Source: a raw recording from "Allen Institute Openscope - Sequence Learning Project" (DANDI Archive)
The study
Head-fixed mice on a running wheel passively watch three 2 s natural movie clips (A, B, C) while two-photon imaging covers four visual cortical areas at two depths each. Random-order sessions with grey screens come before and after training on the fixed sequence A-B-C. The project asks whether cortical neurons come to predict a learned sequence, and whether this is common to several areas.

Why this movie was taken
It is one excerpt of many, not chosen for its content, from a random-order session after two training sessions on record. Awake female mouse 677038 (109 days, Cux2-CreERT2;Camk2a-tTA;Ai93) expresses GCaMP6f in upper-layer excitatory neurons (brighter when a cell fires). Area PM, 177 µm deep, 51 min into the session. Left: fluorescence; right: dF/F against each pixel's clip median, 0 to +34%, extra smoothing. Flickering speckle is noise. 142 frames, 0 to 59.26 s, about 0.42 s each (4 raw frames averaged); 1.2 µm pixels; motion-corrected. Clip onsets (s): A 14.7, 18.8, 30.8, 36.8; B 24.8, 34.8, 42.8, 46.8, 48.8, 56.8, 58.8; C 2.7, 10.7, 16.8, 22.8, 28.8, 38.8, 40.8; grey otherwise. Recorded running speed is 0 throughout.

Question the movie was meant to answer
Which cells, if any, change fluorescence, when, and does this relate to the clips or grey screen?

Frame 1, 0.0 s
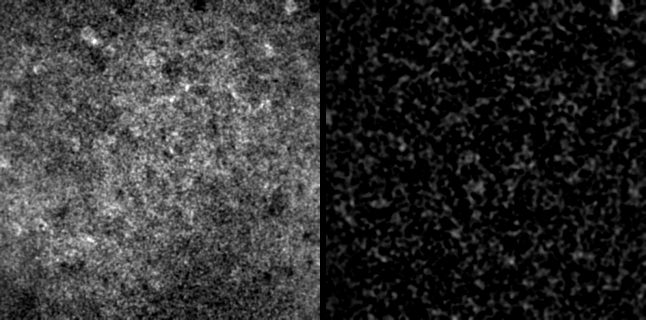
Upper-layer excitatory neurons of area PM, a higher visual area, are being watched in an awake, motionless mouse. These pyramidal cells receive input from primary visual cortex, other cortical areas and thalamus, and local inhibition normally keeps their firing sparse. When one spikes, voltage-gated channels admit calcium, which binds GCaMP6f and brightens the cell within about a tenth of a second; the signal then decays over several tenths of a second or longer after a burst, so each averaged frame shows recent spiking rather than single spikes. The experiment asks whether particular cells respond to clips A, B or C, or fire during grey, after training on A-B-C. Random order lets stimulus preference be separated from the learned sequence, though one minute offers few repeats.

The screen is now grey, 2.7 s before the first C, and the population is mostly quiet. Resting fluorescence comes from dim somata and a diffuse mesh of dendrites and axons, with a few brighter cells or processes and dark gaps that are probably vessels or unlabelled cell bodies. One compact, cell-sized patch at the top edge of the field stands above its clip median, so that neuron was probably active spontaneously. Two fainter patches near the centre, one ring-like, may be weakly active somata, but are barely above the noise.

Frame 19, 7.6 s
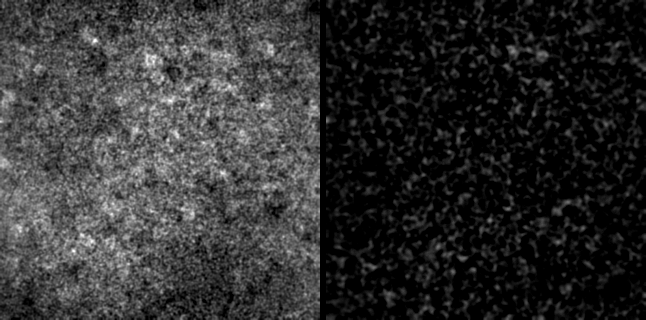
Single neurons fire briefly and at different times, so activity in this patch of PM stays sparse. The top-edge neuron is back near baseline by 1.3 s, when a compact spot, a small soma or a dendrite cut across, flashes in grey for two frames and is gone by 2.1 s. During C (2.7 to 4.7 s) faint patches appear from 3.4 s, and at 4.6 s, 1.9 s into the clip, a right-hand soma and a smaller upper-central patch rise together.

The strongest event comes at 5.0 s, about 0.3 s after C ends: an upper-central soma, ring-shaped at rest, brightens by about a third, probably from a burst of spikes, and has lost most of that by 5.5 s as calcium is cleared and unbinds from GCaMP6f. It was still at rest at 4.6 s, so an offset response or spontaneous firing fits better than a response to the clip itself; later C repeats can test this. At 5.5 s, in grey, a lower-left spot and an upper-left ringed soma flash for a single frame, then weaker cells rise at 6.3 s, and the population is quiet again by 7.6 s.

The diffuse signal also rises by about 2.5% around the onset of C, a small shared change without matching somatic firing.

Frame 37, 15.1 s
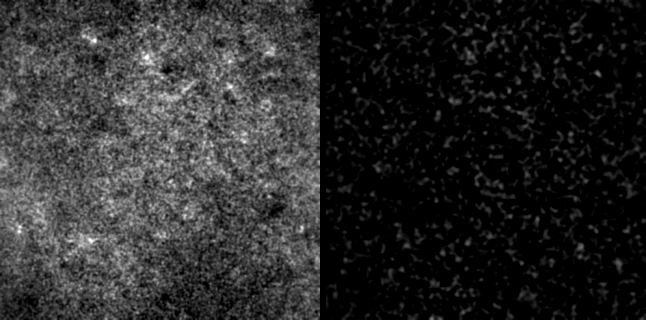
Neurons keep taking single turns, in grey as well as during this second C. At 8.4 s, in grey, a cell at the lower-left edge and a lower-central soma brighten strongly together, with a fainter one above centre, so strong firing here needs no clip. The edge cell is fading by 8.8 s and the others are gone. Early in C, at 11.3 s, a patch left of centre rises modestly for two frames.

An upper-right soma, already visible at rest, then brightens by about a quarter at 12.6 s, 1.9 s after clip onset, after being at rest at 12.2 s; half is lost by 13.0 s and the rest by 13.4 s. A short burst, its calcium then cleared, would explain this. It showed no comparable rise around the first C, so this is either an unreliable late-clip response or spontaneous firing. A second cell left of centre starts to rise as the clip ends and reaches the dF/F ceiling at 13.4 s, 0.7 s into grey, so it may be driven by the clip's end or fire by chance. The upper-central cell that fired after the first C stays at rest throughout, which weakens an offset response.

About 0.4 s into A, no cell clearly stands out; streaks in the fluorescence there probably reflect brief brain motion.

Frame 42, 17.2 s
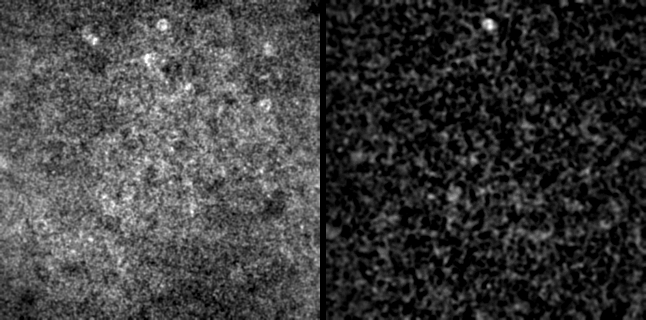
Clip A draws little visible firing from this patch. Only a compact spot in the lower left, a small soma or process, flashes at 15.6 s, 0.9 s into the clip, and is gone by 16.0 s. The diffuse signal sinks meanwhile to its lowest so far by 16.4 s, late in the clip.

Activity returns around the switch to C at 16.8 s. A left-edge cell and a smaller upper-right spot rise first. By 17.2 s both have faded and a ring-shaped soma near the top of the field is bright, having been inconspicuous one frame earlier. Its dark centre fits GCaMP6f excluded from the nucleus, and its fast rise suggests a short burst about 0.4 s into C.

The diffuse signal also climbs by about 10% across the field between 16.4 and 17.2 s. It rose by about 2.5% early in both previous Cs, so this is a larger version of something already seen. Resting somata keep their sharpness, so a focus shift explains little of it. Dark gaps brighten nearly as much as somata, so the signal is diffuse light over the whole field: probably out-of-focus dendrites and axons driven by the new clip, although stray light from the screen cannot be excluded.

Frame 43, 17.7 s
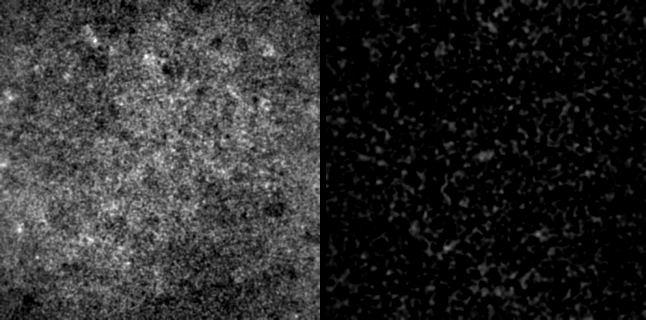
The brief rise at the start of C has ended, and PM is back to low activity 0.9 s into the clip, with no soma clearly firing. The ring-shaped neuron near the top of the field seems to vanish from the dF/F in one frame, but that is partly because the diffuse signal drops by about 4% everywhere. Set against its surroundings, the cell has lost roughly half its rise, which is how GCaMP6f should fall after a few spikes as calcium is pumped out and unbinds.

Resting somata soften slightly in the same step, so a small focus shift may contribute. It is far too slight to carry a soma out of view, and the field does not move sideways, so a short burst remains the best reading of this cell. The diffuse drop is shared by dark gaps and somata alike, as the rise was. Sustained drive from C is not visible here; the faint patches near and below the centre barely exceed noise.

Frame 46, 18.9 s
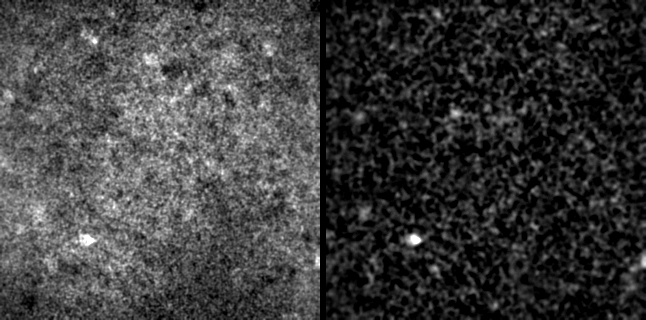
One lower-left neuron dominates an otherwise quiet patch of PM, having most likely fired a burst late in C. It is inconspicuous at 17.7 s but exceeds the dF/F ceiling at 18.1 s, about 1.3 s into the clip. It falls to about half its rise at 18.5 s and is nearly as bright again at 18.9 s, just after the switch to A.

Two bursts with calcium clearance between them fit best. Resting cells stay equally sharp and in place at 18.5 s, so brain movement does not explain the dip, though a shared fall in the diffuse signal makes it look deeper. The first burst belongs to C; the second comes too close to the switch to assign to either clip. This neuron lies about 70 µm from the lower-left spot seen at 15.6 s during A, so they are different structures.

The diffuse signal jumps by about 6% at 18.9 s, dark gaps included, much as it did at the previous clip switch. A few patches left of centre rise weakly at 18.1 s. By 18.9 s a right-edge cell and an upper-central patch have brightened, probably too early to credit to A.

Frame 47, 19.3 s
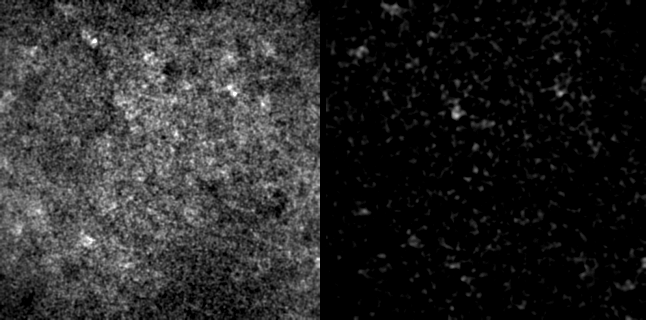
The lower-left neuron's event is ending, and clip A has evoked no strong somatic response about 0.5 s after onset. Its signal falls to about half against its surroundings in one frame, the pace expected as calcium is cleared after a short burst, and the cell remains visible in the fluorescence. The drop looks steeper because the diffuse signal falls by about 6% across the field in the same step.

Resting somata do not lose sharpness and the field does not shift, so the shared fall is not a change of focal plane. Dark gaps dim about as much as somata, and the previous A also pulled the diffuse signal down, so the clip itself may set this level.

An upper-central patch persists despite the shared dimming and now stands out most, which fits weak local activity. It was already raised at 18.9 s, so it probably began too early to be a response to A. The right-edge cell has largely faded, and weak patches near the top and at upper right are too faint to call firing.

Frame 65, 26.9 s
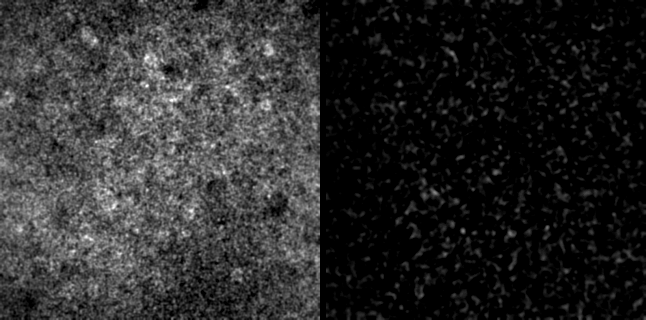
PM stays sparse, but one small structure has now fired in both A clips. The lower-left spot seen 0.9 s into the first A brightens modestly again at 19.8 s, 1.0 s into the second, and is gone by 20.2 s, a candidate A response. In the same frame the ring-shaped soma near the top, last active early in C, and a compact right-hand spot brighten strongly, so the ring cell is not selective for C. The population is then nearly silent until a right-edge cell and one below and left of centre rise in grey at 21.9 s.

During the fourth C, a right-hand soma, at rest at 22.7 s, exceeds the dF/F ceiling at 23.1 s, 0.3 s after onset, and is half gone by 23.5 s. It also rose late in the first C. An upper-left soma starts at 23.5 s and peaks at 24.4 s, as two smaller cells below it fire at 24.0 s; one of them also fired as the second C ended. Visual drive could recruit each at its own moment, but none did so on most repeats. The compact right-hand spot fires again 1.3 s into B.

The diffuse signal sinks during A, rises about 6% early in C, sinks by its end and rises about 7% again at B, so the rise is not selective for C.

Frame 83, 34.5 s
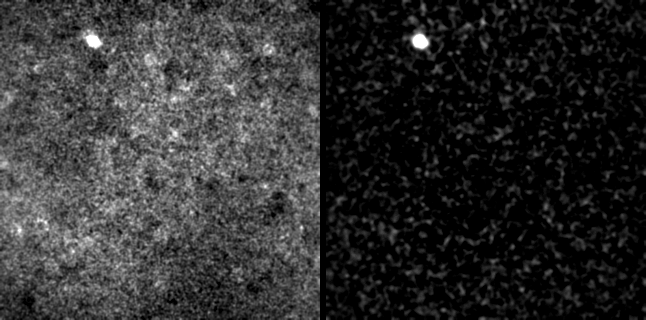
One upper-left neuron fires the largest event so far, and its processes fire with it. It is at rest at 32.4 s, but at 32.8 s, as A gives way to grey, its soma brightens by about 35% and thin, branching processes light up around it, some more than 100 µm away. These are probably its own dendrites, or part of its axon, filled with calcium by a strong burst. They are almost dark again by 33.2 s, whereas the soma holds its brightness to 34.5 s. Thin processes clear calcium faster than a soma, so a burst at the start that left a large somatic load explains this better than steady firing. A late-A response, an offset response or spontaneous firing all fit.

The lower-left spot active in both earlier A clips fires in the third too, from 31.5 to 32.4 s, which strengthens it as an A response.

Other neurons take single turns: two lower cells at 27.3 and 27.7 s and one left of centre at 28.6 s, all in grey. In C, the upper-left ringed soma that flashed in grey at 5.5 s fires 0.6 s after onset, and a compact spot right of centre at 30.3 s. The diffuse signal changes little in this C, dips late in C and in A, and returns to a steady level in grey.

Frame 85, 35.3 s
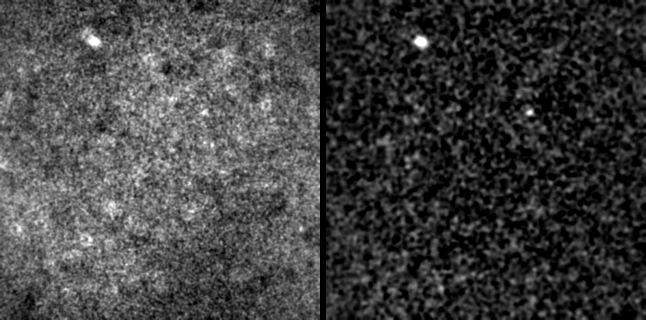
The upper-left neuron is starting to clear the calcium from its long event, and the onset of B at 34.8 s brings no visible new burst from it. Its soma holds a steady 35% or so above rest from 32.8 s through 34.9 s, and only at 35.3 s does it fall, by about a third, while still above the dF/F ceiling. Its processes stay dark, which argues against renewed strong firing. Being bright for about 2.5 s after its burst fits a large calcium load, perhaps with some continuing spikes in the soma. The fall occurs while the diffuse signal rises, so calcium removal explains it better than a shared change. The event began before B, so B did not trigger it.

About 0.5 s into B, a compact spot right of centre flashes, probably a small soma or process. The diffuse signal rises by about 6% across the field, as it did early in the previous B. Resting somata barely change sharpness and dark gaps rise nearly as much as they do, so clip-driven, out-of-focus neuropil fits better than movement; stray screen light remains possible.

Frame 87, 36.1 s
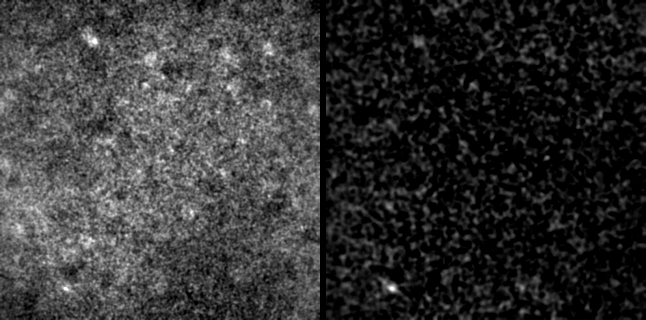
The upper-left neuron has nearly finished clearing the calcium from its long event. Its rise falls from about 24% at 35.3 s to 15% at 35.7 s and 8% at 36.1 s, roughly 3.3 s after it began. Losing almost half in each frame fits calcium extrusion and unbinding from GCaMP6f after firing has stopped or become sparse, so the earlier plateau needed either continued spikes or a saturating load. The cell stays bright in the fluorescence, so it probably has a high resting signal.

B is not visibly sustaining somatic activity in this patch. The spot right of centre is gone by 35.7 s. The diffuse signal gives up a little under half of its early-B rise but is still above its level at clip onset, so drive to the neuropil may be weakening rather than over. Resting somata change sharpness only slightly.

By 36.1 s, 1.3 s into B, a compact lower-left spot with a short tail flashes, probably a small soma or process. It lies about 100 µm from the spot that fired in the three A clips, which stays silent here, so that spot's preference for A is untouched.

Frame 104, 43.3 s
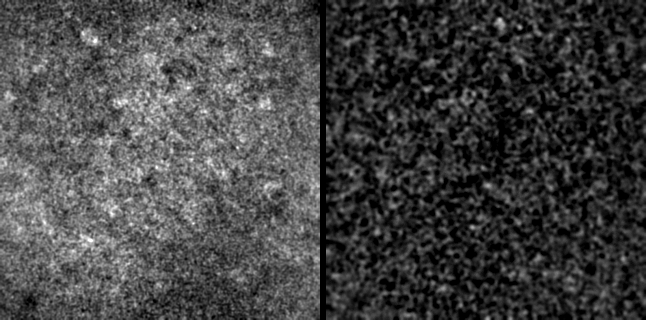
PM stays sparse, yet one structure now looks reliably driven by A. The compact lower-left spot fires at 37.8 s, 1.0 s into the clip. It has fired between 0.7 and 1.6 s into all four A clips and in no B or C. In V1, neurons answer natural clips in such sparse, well-timed episodes (PMC8397750). The upper-left neuron rises again too, at 38.7 s, 1.9 s into A, close to the clip time of its long event, but the first two A clips drew nothing from it.

As B ends, a compact upper-left spot, a small soma or process, appears at 36.6 s and is bright at 37.0 s, 0.2 s into A; late-B content, B's end or chance could explain it. A left-edge cell then exceeds the dF/F ceiling for two frames from 37.4 s. A cell left of centre fires 0.7 to 1.1 s into C; it rose weakly at that point of the second C, but not in the others. The back-to-back C that follows is almost silent 1.2 s in.

The diffuse signal rises early in both Cs and falls later in each. At 43.3 s, 0.5 s into B, it rises about 6% without strong somatic firing. This third early-B rise comes straight after C, so it needs no grey, and dark gaps share it fully.

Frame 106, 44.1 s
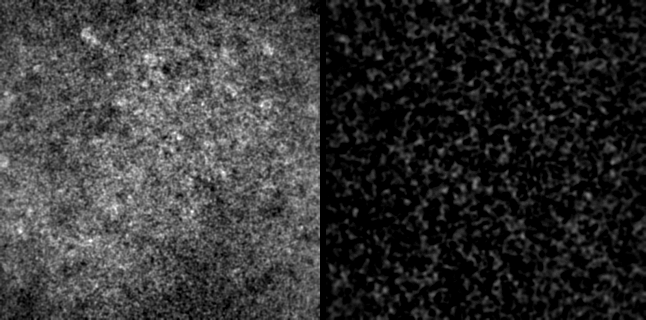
The early-B rise in the diffuse signal is fading, and no neuron in this patch of PM clearly fires as the clip continues. The signal slips a little by 43.7 s and further by 44.1 s, 1.3 s into B, having by then lost over half of its rise but still lying above its level at clip onset. This graded fall fits many dendrites and axons clearing calcium as the input brought by clip onset adapts or is curbed by inhibition. The weak spot near the top at 43.3 s is also gone one frame later, so it was at most a few spikes or noise.

Movement is a weak rival: resting somata keep nearly the same sharpness as the signal falls, and the field does not shift. Light from the changing clip reaching the detector remains harder to exclude, since dark gaps dim along with the cells.

The lower-left spot that flashed 1.3 s into the previous B does not repeat at the same point here, which weakens it as a clip-locked response.

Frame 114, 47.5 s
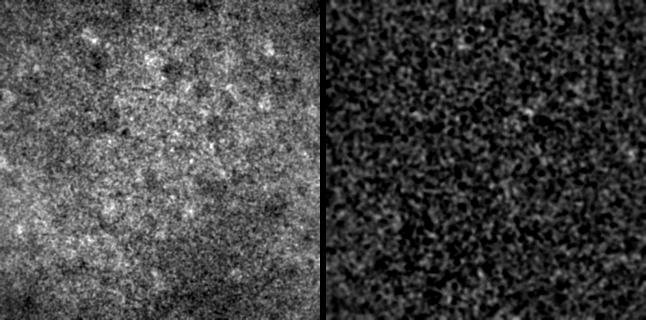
A compact upper-left spot fires again as B ends, and the diffuse signal rises again when the next B begins. The spot is bright at 45.0 s, 0.2 s after B gives way to grey. It flashed around the end of the previous B as well, then with A following, so late-B content or B's end suits it better than the stimulus that follows.

In the same frame a compact spot above centre brightens with a thin process running from it for some 50 µm, so this is probably a stretch of dendrite or axon. The spot stays bright through 45.8 s and is gone by 46.2 s, long enough for a burst or repeated spikes. A bottom-edge cell then exceeds the dF/F ceiling at 46.2 s, still in grey, so B did not trigger it.

At 47.1 s, 0.3 s into B, an upper-central patch brightens with the spot right of centre that flashed early in the B at 34.8 s. The patch is lost and the spot weaker by 47.5 s, so any onset response is transient. The diffuse signal, low late in the previous B and through grey, climbs about 6% by 47.5 s. This is the fourth early-B rise; two have followed grey and two have followed C, so the preceding stimulus matters little.

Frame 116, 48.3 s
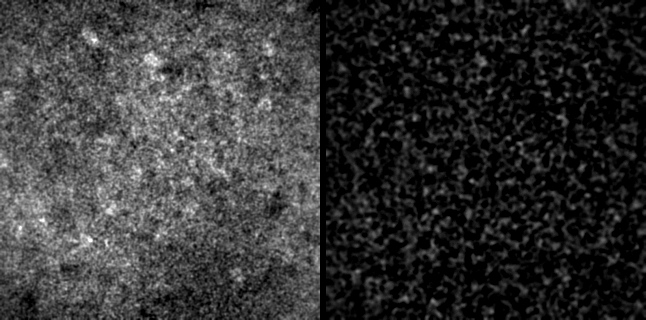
The early-B rise in the diffuse signal is subsiding, and this patch of PM is quiet again before the clip ends. The signal falls across the field in two steps, slightly by 47.9 s and further by 48.3 s, 1.5 s into B, when a little over half the rise has gone. The previous B followed much the same time course, which supports a shared drive arriving at clip onset in many dendrites and axons, followed by calcium clearance as the drive adapts or inhibition curbs it. The fall is the same in dark gaps and resting somata, and sharpness does not change, so it is not a focus shift, though stray screen light would also behave this way.

The spot right of the upper-central patch is gone by 47.9 s, so any firing there was short. The upper-central soma that fired just after the first C shows at most a faint rise at 48.3 s, and the upper-left cell's brightness is resting signal, not new spiking. The next B starts at 48.8 s with no gap, so it can test whether a repeat of the same clip still drives the diffuse signal.

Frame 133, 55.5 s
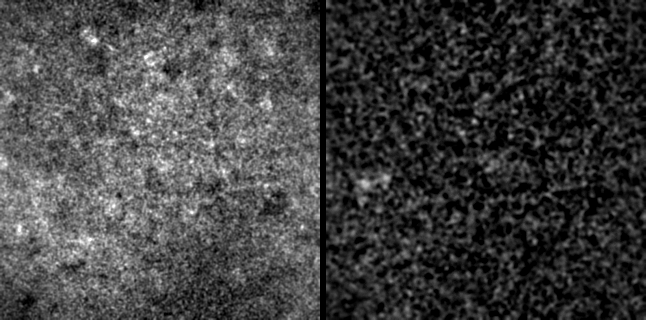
The compact upper-left spot has become a strong candidate for a B-locked response. It fires at 48.8 and 49.2 s, as one B gives way to the next, and again at 50.9 s, 0.1 s into grey. It has now marked four B endings in a row, whether A, grey or B came next, missing only the first at 26.8 s, and has been silent otherwise. Late-B content or the clip's offset could drive it; anticipation of a particular next clip would not fit. The spot above centre, on the thin process, is also active at 50.9 and 51.3 s, again as B gives way to grey, but it skipped other B endings.

The back-to-back B raises the diffuse signal by about 5% from 48.8 to 49.6 s, much like earlier Bs, so a repeat of the same clip still drives it.

In the long grey, a left-side region is hazily active from 52.5 s and strongest at 55.1 to 55.5 s, probably spontaneous activity in dendrites or out-of-focus cells. The diffuse signal also stays high throughout and creeps up by nearly 3% to 55.5 s, so something besides clips moves it; slowly rising arousal in this motionless mouse is a guess.

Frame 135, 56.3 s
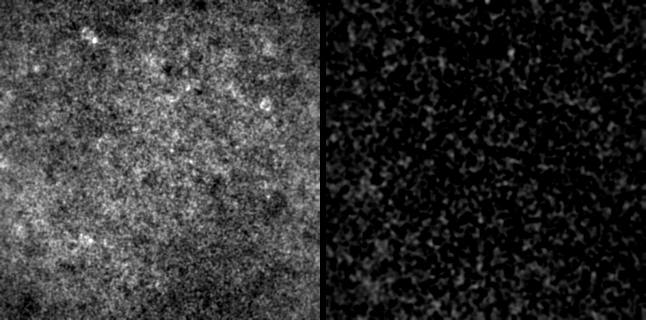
The left-side activity ends and this patch of PM falls back to a quiet state, 5.5 s into grey and 0.5 s before the next B. The broad patch loses most of its dF/F by 55.9 s and leaves only a faint haze at 56.3 s, as expected when dendrites or out-of-focus cells stop firing and clear calcium.

The diffuse signal, raised since early in this grey period, now falls by about 3% in the same two steps, as fast as the decline after early-B rises. No clip changes here, so the network itself or a passing change in arousal can move the neuropil signal, not only visual input. Resting somata also lose about a tenth of their sharpness, and here, unlike in the B rises, they dim more than dark gaps do, so a focus shift may contribute to the fall.

The ringed upper-right soma shows no dF/F rise, so its clear outline is resting signal rather than spiking. A tiny spot near the top is too weak to call firing. This falling baseline sets up a useful test of the coming grey-to-B change.

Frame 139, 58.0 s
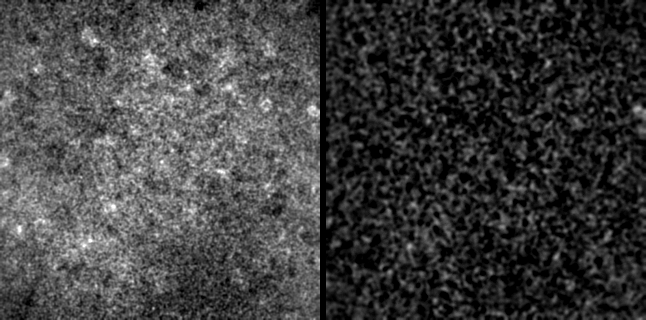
The diffuse signal builds after B replaces grey, but more slowly than in the earlier repeats. It is at its lowest at 56.7 s, rises slightly by 57.2 s and keeps climbing at 57.6 and 58.0 s, 1.2 s into the clip. This favours clip-driven input to many dendrites and axons, and the low level just before onset makes it a fairly clean grey-to-B change. The two previous grey-to-B rises were already fading by about 1 s, so their brief time course is not fixed; arousal, spontaneous input or a focus shift could add to this one, and resting somata again change sharpness.

An upper-right neuron beside the ringed soma exceeds the dF/F ceiling at 56.7 s, probably from a short burst that began too early to credit to B. It is lost by 57.2 s, with at most a faint return at 57.6 s. A right-edge cell brightens at 58.0 s, a possible weak mid-B response, but one instance cannot show that.

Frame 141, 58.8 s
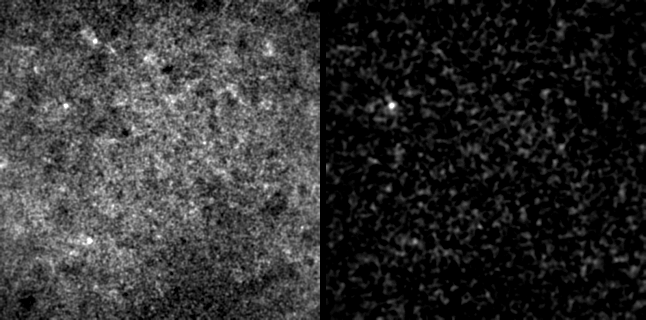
The compact upper-left spot marks the end of a B once more, as the diffuse response to the clip subsides. The spot, a small soma or process, goes from near noise at 58.4 s to strongly bright at 58.8 s, as this B gives way to the next. It sits exactly where the earlier B-end flashes were, so it has now fired within about 0.3 s of the end of five of six Bs and at no other point of the minute. A short burst locked to late-B content or to B's offset explains this well; chance does not.

The field-wide signal eases by 58.4 s and falls further by 58.8 s, 2.0 s after onset, though it stays above its level before the clip. Many dendrites and axons clearing calcium as the clip's drive weakens would explain this, and the fall comes later than in the two earlier grey-to-B trials. Resting somata sharpen between 58.0 and 58.4 s but not in the last, larger step, so focus does not account for the fall.

The right-edge cell is lost from the dF/F by 58.4 s, so its possible mid-B response was brief at most.

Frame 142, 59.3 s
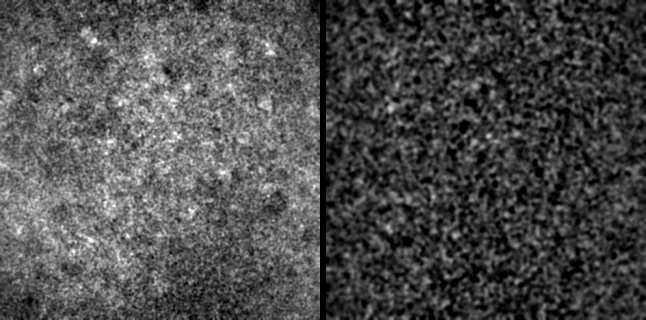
The diffuse signal of PM rises again about 0.5 s into this B, although B follows B with no grey between them. The dF/F lifts by about 6.5% to its highest of the minute, while no soma clearly fires. All seven B onsets have now brought such a rise. Dark gaps and resting somata brighten equally, and sharpness falls only slightly, so focus is a poor explanation: a fresh volley of input seen as out-of-focus neuropil fits, with stray screen light the main rival.

The compact upper-left spot falls to a faint remnant in one frame, as expected after a short burst whose calcium is being cleared. It does not carry on into the new B, so it belongs to the end of the clip and not to the start.

Over the minute, most neurons fired sparsely in both clips and grey without repeating. Two small structures did repeat: the lower-left spot about 1 s into all four A clips, and this upper-left one at five of six B endings. The diffuse signal also followed the clips, so visual drive is present here beneath a largely unreliable single-cell record.

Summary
In this PM patch, upper-layer excitatory neurons receive visual and recurrent input while inhibition keeps firing sparse. Spikes admit calcium, GCaMP6f brightens, and clearance dims it. Most of the resting mouse's neurons took brief, scattered turns, in clips (12.6, 18.1, 23.1, 24.4 s) and in grey (5.0, 8.4, 13.4, 46.2 s). Two small structures, each a small soma or process, repeated. A lower-left spot fired 0.7 to 1.6 s into all four A clips (15.6, 19.8, 31.5 to 32.4, 37.8 s) and in no B or C. An upper-left spot fired around the end of five of six Bs (36.6 to 37.0, 45.0, 48.8 to 49.2, 50.9, 58.8 s). The largest event was an upper-left neuron's burst at 32.8 s, with branching processes lit in the same frame; its soma stayed bright until about 35.3 s.

Diffuse signal rose by about 5 to 7% early in all seven Bs and fell by the end of the six shown in full. It rose briefly at most C onsets, sank during A, and on average stayed level in grey, apart from a sustained rise from 51 to 55.5 s.

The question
Largely answered for this minute. Single cells change fluorescence at the times above, and most do so without a reliable relation to clip or grey. Two structures are clip-locked: one to A, one to the end of B. The field-wide signal is clip-locked too: clip identity and time within the clip explain 44% of its fast variance, more than any time-shifted alignment did (33% at most). Sideways movement is at most 0.5 µm and sharpness is unrelated to field brightness, so movement is not its main cause. Whether it is neuropil or partly stray screen light is open. One minute cannot test sequence learning or prediction.

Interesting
1. The upper-left spot marks B's end whether A, grey or B follows, so it prefers late-B content or B's offset and does not depend on one particular next clip. At the matching place in another session of this mouse, a week later, a spot fired just after four of five B endings and at no other time. I am fairly confident. Shortened and extended B clips would separate content from offset. The A-locked spot was silent in that session, so its preference is confident here but not shown to last; in V1, movie responses keep their timing but vary in gain over weeks (PMC8397750).

2. The upper-left neuron's processes were almost dark within a frame while its soma stayed bright for about 2.5 s. A strong initial burst with slow somatic clearance fits; continued somatic spiking or abnormal health are alternatives. I am confident of the event, not the mechanism. Full-rate imaging of soma and processes, with electrical recording, could separate these.

3. The diffuse rises in B lift dark gaps about as much as somata, so they do not come from the cells in focus. Similar time courses appeared in that later session and, weakly, in area AM of another mouse, as expected of either neuropil drive or light from the clip. Showing the clips with the laser off, or with the indicator absent, would tell.

